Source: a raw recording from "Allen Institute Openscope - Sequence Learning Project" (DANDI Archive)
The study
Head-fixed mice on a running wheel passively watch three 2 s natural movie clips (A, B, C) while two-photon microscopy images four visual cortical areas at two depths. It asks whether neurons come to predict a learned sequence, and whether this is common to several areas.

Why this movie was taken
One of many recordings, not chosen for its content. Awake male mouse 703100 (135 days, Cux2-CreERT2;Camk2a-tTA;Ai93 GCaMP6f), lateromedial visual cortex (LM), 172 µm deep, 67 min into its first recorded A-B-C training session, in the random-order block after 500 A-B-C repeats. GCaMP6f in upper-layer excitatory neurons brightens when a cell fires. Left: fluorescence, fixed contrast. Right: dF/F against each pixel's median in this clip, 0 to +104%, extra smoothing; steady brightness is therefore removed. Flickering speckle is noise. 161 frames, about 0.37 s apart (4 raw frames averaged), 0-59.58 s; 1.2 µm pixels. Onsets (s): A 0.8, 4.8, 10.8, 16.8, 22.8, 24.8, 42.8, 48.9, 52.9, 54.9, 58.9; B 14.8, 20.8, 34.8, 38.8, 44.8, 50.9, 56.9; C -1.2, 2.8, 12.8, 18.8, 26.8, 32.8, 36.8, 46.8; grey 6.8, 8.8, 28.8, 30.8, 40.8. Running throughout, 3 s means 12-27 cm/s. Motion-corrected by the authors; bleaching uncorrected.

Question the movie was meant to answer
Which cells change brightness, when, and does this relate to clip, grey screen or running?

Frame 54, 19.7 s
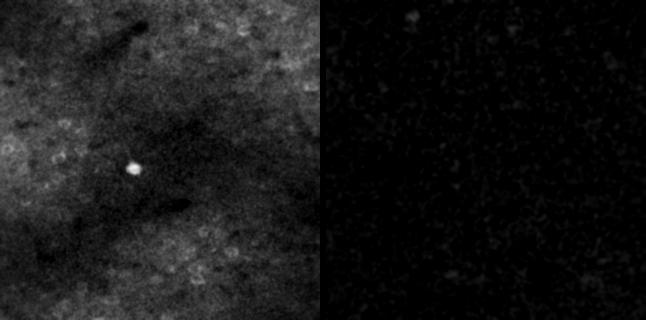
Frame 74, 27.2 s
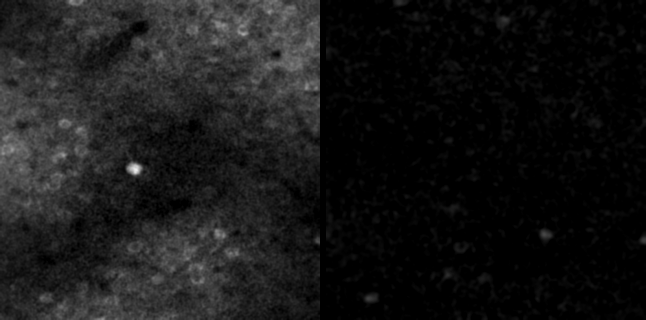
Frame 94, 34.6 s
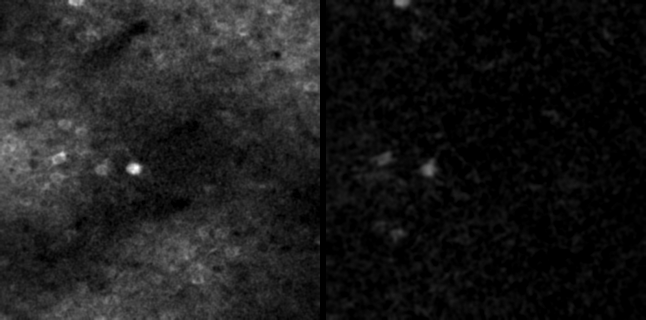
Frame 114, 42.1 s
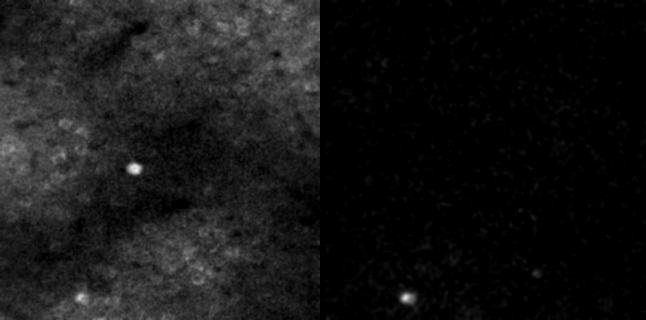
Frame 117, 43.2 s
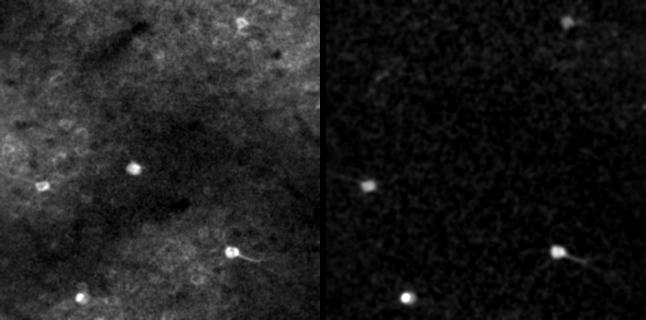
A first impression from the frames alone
The all-or-none B response strictly alternates between presentations, consistent with a 6-10 s refractory state. The notes record strong responses to B at 14.8, 34.8, 44.8 and 56.9 s and almost none at 20.8, 38.8 and 50.9 s, but call this unexplained variation. In order this is yes-no-yes-no-yes-no-yes. It also sorts by time since the cell's last burst: B returning 4-6.1 s after a burst fails, and B returning 10-20 s after a burst succeeds. The preceding clip does not sort it: B after C gave yes, no, yes, no, and B after A gave yes, no, yes. Time since the last B does not either, since about 6 s gave both outcomes. A slow afterhyperpolarisation, inactivation or input depression triggered by the cell's own burst would fit. With four successes in seven, only 1 of 35 orders alternates perfectly. The pattern was noticed after the fact, so it is a hypothesis; gaze or arousal remain alternatives.

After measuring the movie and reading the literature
One neuron's yes-no-yes-no answers may be chance
One visual-cortex neuron really did fire to every other showing of the same film clip (4 of 7), but so short a run, picked from many neurons, does not show that it needs seconds to recover, and ordinary trial-to-trial unreliability explains it as well.

The tests that would settle this, the same cell's other B showings and its eye position, cannot be run on these files. What is seen is solid but small. One neuron in the lower LM field fired strongly at 4 of 7 showings of clip B, in strict alternation: 73-86% dF/F at 14.8, 34.8, 44.8 and 56.9 s, and 1-5% at 20.8, 38.8 and 50.9 s. Changing the ROI or neuropil correction does not alter the order, and the tissue did not move. Preceding clip, time since the last B and running do not explain it.

The proposed refractory state is untested as a mechanism, and the evidence offered does not support it over chance. In a perfectly alternating cell every failure must fall one B interval after a burst and every success two, so sorting by time since burst repeats the alternation (inference). The cell was chosen after the fact: it is 1 of 22 eligible cell-clip pairs here, and shuffled orders yield at least one as extreme in 22% of cases, or 22-47% across criteria and movies. Tested directly, 0 of 3 responses within 6.5 s of its own burst has p 0.059 even without correcting for selection.

Other cells give no general effect. They answered 43 of 67 showings within 6.5 s of their own response here, and 78 of 121 over all movies, no fewer than shuffled order predicts. Five other clean all-or-none pairs answered 4 of 11, also as expected. That class is too small to exclude suppression in some cells.

Some measurements lean the other way. One B cell in rec_16015674 gave strong responses only 10-12 s apart and weak or absent ones 4-8 s after each. Yet its responses are graded, its first B was weak without a preceding burst in the clip, and shuffling gives p 0.18-0.40. In the main movie, a second cell fired strongly at two of the target's three failures and weakly at its successes, which favours a changed retinal image, though the third failure and the population do not clearly agree.

Slow afterhyperpolarisations of about 30 s exist in visual cortex, but after 20 s of driven firing. Brief, well-timed, unreliable responses to repeated movies are already described in mouse V1, and behavioural state adds to such variability. The record reports no such analysis, and no paper from the dataset was found. What is left as new is the order of seven trials in one cell. I judge chance unreliability, with or without gaze, about 75% likely and a true refractory state about 10%.

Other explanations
1. Burst-triggered suppression lasting 6-10 s in this cell: about 0.1. FOR: all seven trials fit; strong bimodality; only 1 of 35 orders alternates; the weak 7.1 s event does not contradict it. ALSO FOR, and against my reading: a B cell at (149,26) in rec_16015674 gave strong responses only at 28.9, 38.9 and 50.9 s (46-55%), 10 and 12 s apart, and weak or no ones 4-8 s after each. It does not fit cleanly: it gave weak clip-locked responses (12-19%) at several other showings, including 4, 6 and 8 s after a burst, so it is graded; its first B (20.9 s), with no earlier event above 12% in the clip, was also weak (19%); shuffle p 0.40 at 6.5 s and 0.18 at 8.5 s. A pair at (94,34) had 0 of 1 and is also compatible. AGAINST: points (a)-(e). Known visual-cortex slow AHPs of about 30 s followed 20 s of current injection; V1 population adaptation faded beyond 2 s.
2. Gaze or retinal input differing between showings: about 0.2, inside the 0.75. FOR: the cell at (163,22) gave 112% and 49% at two of three failures and 9-12% at or below at all four successes; at the third failure 14% was no different. AGAINST: the population did not clearly separate success from failure (rank 8-11 of 35 with 1.2 s windows, 3-6 of 35 with 2 s). No eye data.
3. Recovery during grey screen: about 0.05. Grey ended 2-4 s before three successes and about 6-10 s before failures, but 14.1 s before the fourth success (caption timings).
4. Running or arousal: about 0.05. Speed overlaps; pupil unavailable.
5. Artefact: below 0.02.

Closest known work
Nearest opened: PMC8397750, mouse V1 L2/3 responses to repeated natural movies are brief episodes (about 0.6 s) with high trial-to-trial variability. Same: brief, precisely timed, unreliable responses. Differs: V1, GCaMP6s; no test of time since the cell's own burst in the passages read. Left as new: only the order of 7 trials in one LM cell.
PMC4224415 (opened): slow AHP (28-33 s) in visual cortex neurons after 20 s current injection. Same kind of mechanism; differs in ferret tissue and far longer firing.
PMC10724159 (opened): V1 grating adaptation, no influence of stimuli beyond 2 s. Against a generic 6-10 s effect.
PMC9481246 (opened): behavioural state changes similarity of V1 movie responses between repeats.
PMC13738441 (abstract only): fixational eye movements account for most conditional rate variability in marmoset foveal V1. A lead for gaze.
PMC3789212 (opened): mouse V1 contrast adaptation; passages returned had nothing on recovery time.

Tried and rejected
Motion or focus: rejected. ROI size and neuropil weight: order unchanged in 9 of 9. Running: does not sort. Mean activity before B: 0.95, 1.18, 1.29, 0.88 on successes, 0.31, 1.12, 0.89 on failures, overlapping. Population split over 35 labelings: not clearly significant. Matching the cell 8 days later: local shift near (-2,+8), correlation 0.36-0.54, rings differ; a weak source at (181,268) reached 17% at B 20.9 and 50.9 only, identity unclear, not used. Alternation scan: eight criteria, target always the only hit. Total alternation in this movie was below shuffle (66 against 77 +/- 5.3, lower-tail p 0.024), but not over all movies (125 against 128 +/- 6.8, p 0.35), so I claim no general persistence.

